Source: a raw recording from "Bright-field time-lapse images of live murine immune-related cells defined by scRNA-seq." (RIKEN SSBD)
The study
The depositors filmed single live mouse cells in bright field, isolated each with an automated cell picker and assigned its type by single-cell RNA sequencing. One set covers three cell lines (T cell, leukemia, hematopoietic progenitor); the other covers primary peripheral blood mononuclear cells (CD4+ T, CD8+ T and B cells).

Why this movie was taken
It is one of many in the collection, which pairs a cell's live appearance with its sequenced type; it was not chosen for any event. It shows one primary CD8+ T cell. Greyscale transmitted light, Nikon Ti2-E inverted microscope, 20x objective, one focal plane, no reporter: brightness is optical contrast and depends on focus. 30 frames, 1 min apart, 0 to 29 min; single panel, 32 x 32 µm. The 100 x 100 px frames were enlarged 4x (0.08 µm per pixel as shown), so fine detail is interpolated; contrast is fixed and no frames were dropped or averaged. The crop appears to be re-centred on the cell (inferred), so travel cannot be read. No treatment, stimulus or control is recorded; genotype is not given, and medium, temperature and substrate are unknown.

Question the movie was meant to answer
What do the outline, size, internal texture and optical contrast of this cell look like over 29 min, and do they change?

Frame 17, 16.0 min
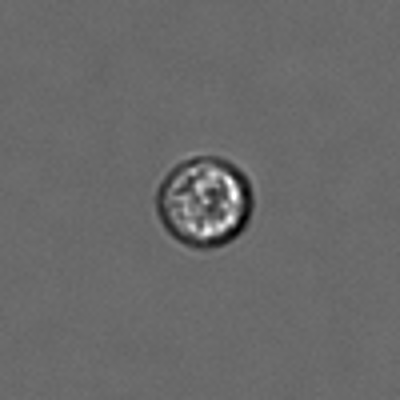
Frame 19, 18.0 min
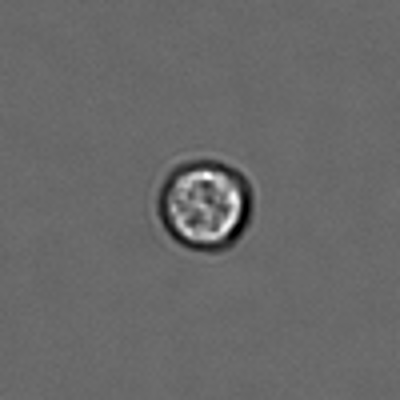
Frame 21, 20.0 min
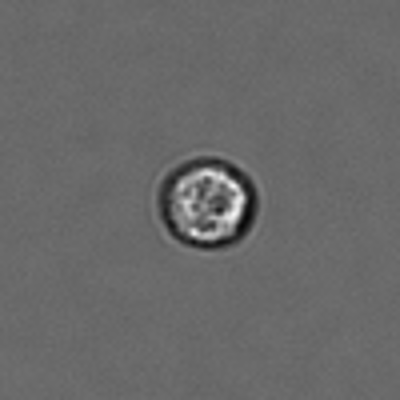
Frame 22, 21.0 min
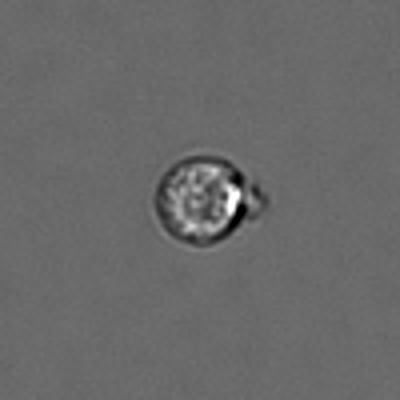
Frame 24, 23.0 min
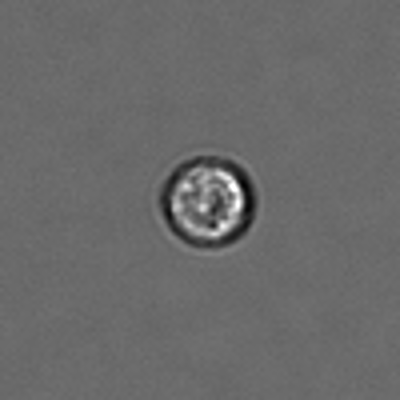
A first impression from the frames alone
A single large lobe, irregular for a bleb, appears and is gone within a minute on an otherwise resting CD8+ T cell. Frames: the edge is closed at 20 min. At 21 min a lobe roughly 1.7 µm long stands out. Its base has a very bright patch between two heavy dark margins, among the strongest contrast in the movie, and its outer edge looks angular and uneven rather than a smooth dome. At 22 min it is gone, and one stretch of rim is faint and ends abruptly. Established: blebs in other cells can grow and retract within one to two minutes, but they are usually smooth and round. Inference: a bleb that the actomyosin cortex retracts remains the leading reading, but the uneven outline leaves room for a ruffle-like or collapsing protrusion, a shed fragment, or a touching platelet. No free particle is visible in the 32 µm field at 20 or 22 min. A platelet-sized particle moving only by diffusion would often still be nearby, so an origin in the cell is somewhat favoured, although flow or loss from focus could hide a particle.

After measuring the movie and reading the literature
A blood T cell's brief ragged bump
A nearly round mouse CD8+ T cell shows a small ragged bump in one of 30 frames taken a minute apart; short-lived bumps also appear on three of five other blood cells checked, so it is probably ordinary surface activity, though one unlabelled frame cannot say what made it.

The tests that would name the cause (membrane and actin labels, a platelet marker, faster frames, the uncropped field) cannot be run on this movie. What follows establishes the event and ranks explanations; the mechanism is untested.

A primary mouse CD8+ T cell stays nearly round for half an hour except in 1 of 30 frames. At 21 min a lobe stands about 1.6 µm out from its right side; before and after, the edge is closed. Contour excess is 1.65 µm against 0.44 ± 0.11 µm in the other frames, though a looser threshold weakens this to z 3.3. The lobe survives averaging to native pixels, with 17 outlying pixels against 0-3 elsewhere, so enlargement did not make it. It is uneven, with a display-clipped bright base between dark margins. At 22 min the lobe is gone but the rim still changes abruptly about 35° away (step 73, against at most 48 outside the event), and by 23 min this too is gone. The cell is not perfectly quiet otherwise: lesser corners or bumps appear at 1, 11, 17 and 27 min.

Short-lived protrusions occur in 3 of 5 other movies, but the count cuts both ways. The three are cells that change shape, including one CD8+ cell with ragged tags and also smooth round knobs. The two other nearly round CD8+ cells show none in 60 frames. So protrusion is seen in 4 of 6 cells, and on a nearly round CD8+ cell in 1 of 3. Opposite focus contrast in most comparison movies limits the likeness.

A protrusion of the cell itself remains the best reading (about 80%). A copy of the lobe placed in the frames before and after was recovered 100 of 100 times when sharp or mildly blurred, but almost never when strongly blurred. A visiting platelet in or near focus inside the crop is therefore unlikely, while one well out of focus or outside the crop is not excluded (about 12%). A ruffle or small pseudopod is slightly favoured over a retracting bleb; that is inference from about five native pixels of reach.

The nearest known work is PMC7028084: Arp3-depleted mouse CD8+ effector cells make blebs of about 3 µm, out in 19 s and back in 32 s, while controls do not bleb. Here only a single unlabelled example is added, in a cell of unknown activation state. The record has no paper text, and the probable source, Jin et al. 2023 PNAS (cited), could not be read. The event is real, probably ordinary, and of low interest.

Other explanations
1. Retracting bleb (about 37%, inside the 80%). For: under 2 min fits T-cell blebs (expansion 19 s, retraction 32 s, about 3 µm); smooth bleb-like knobs in plate3_77. Against: uneven outline; in a check control cells did not bleb, though those were effector cells in collagen.
2. Platelet or debris touching for under 2 min (about 12%). For: right size; platelet-CD8 aggregates occur in human blood; strong defocus or a position outside the crop would hide it; two other round CD8+ cells lack lobes. Against: nothing in or near focus in frames 21 or 23; rim still disturbed at 22 min about 35-50° away.
3. Fragment shed by the cell (about 5%). For: narrow neck. Against: no fragment at 22 min; body area 57.6 then 56.6 µm2, within scatter.
4. Early death or damage (about 2%). Against: one event, then 7 min round at normal size.
5. Imaging artefact (about 1%). Against: far above noise, survives native averaging, rest of frame normal.

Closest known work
Nearest: PMC7028084 (opened). Primary mouse CD8+ effector T cells with reduced Arp3 form balloon-like blebs, about 3 µm, 19 s out and 32 s back; controls make lamellipodia and no blebs. Same: cell type, size, time scale. Differs: activated, migrating, knocked down, in collagen, many blebs. What is left as new is only one unlabelled example on a nearly round blood CD8+ cell.
PMC9337749 (opened): review; blebs grow over tens of seconds and can retract by actomyosin contraction. Same time scale; not about resting T cells in the passages read.
PMC13213987 (opened): inward membrane folds at the bleb base during expansion (Ba/F3 and other cells, fluorescence). Untested relative of the bright base.
PMC10562802 (opened): rounded naive human CD4+ T cells polarise with CCL21; no single transient lobe in the passages read.
PMC9120544 (opened): platelet-CD8 T cell aggregates in human blood, flow cytometry; supports only the platelet rival.
PMC11081631 (opened): same picking system, RPE cells; no protrusions in the passages read.

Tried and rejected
- Contour at threshold 8: weaker (z 3.3), and another frame reaches 1.03 µm. Threshold 20 did not run.
- First outside-signal table mis-centred frames 2, 3, 7 and 8; replaced by a check.
- Faintness of the rim at 22 min: not an outlier; only its abruptness is.
- Volume loss or shedding: no area change beyond scatter.
- Particle search: negative; now calibrated and blind to strong defocus.
- Body-opening hits miss tags seen by eye in plate3_77 frames 1 and 25 and absorb large knobs (frames 4, 11, 12) into the body, so they are not a full protrusion count. By-eye calls were not blinded.
- Withdrawn from my first draft: that uneven outlines are the rule; plate3_77 has about as many smooth knob frames as ragged ones.
- A check's extension in plate1_29 frames 3-7 is a touching neighbour.
- A check returned nothing and was rerun in two parts.
- plate3_56 and plate3_7 not opened (5-movie limit).

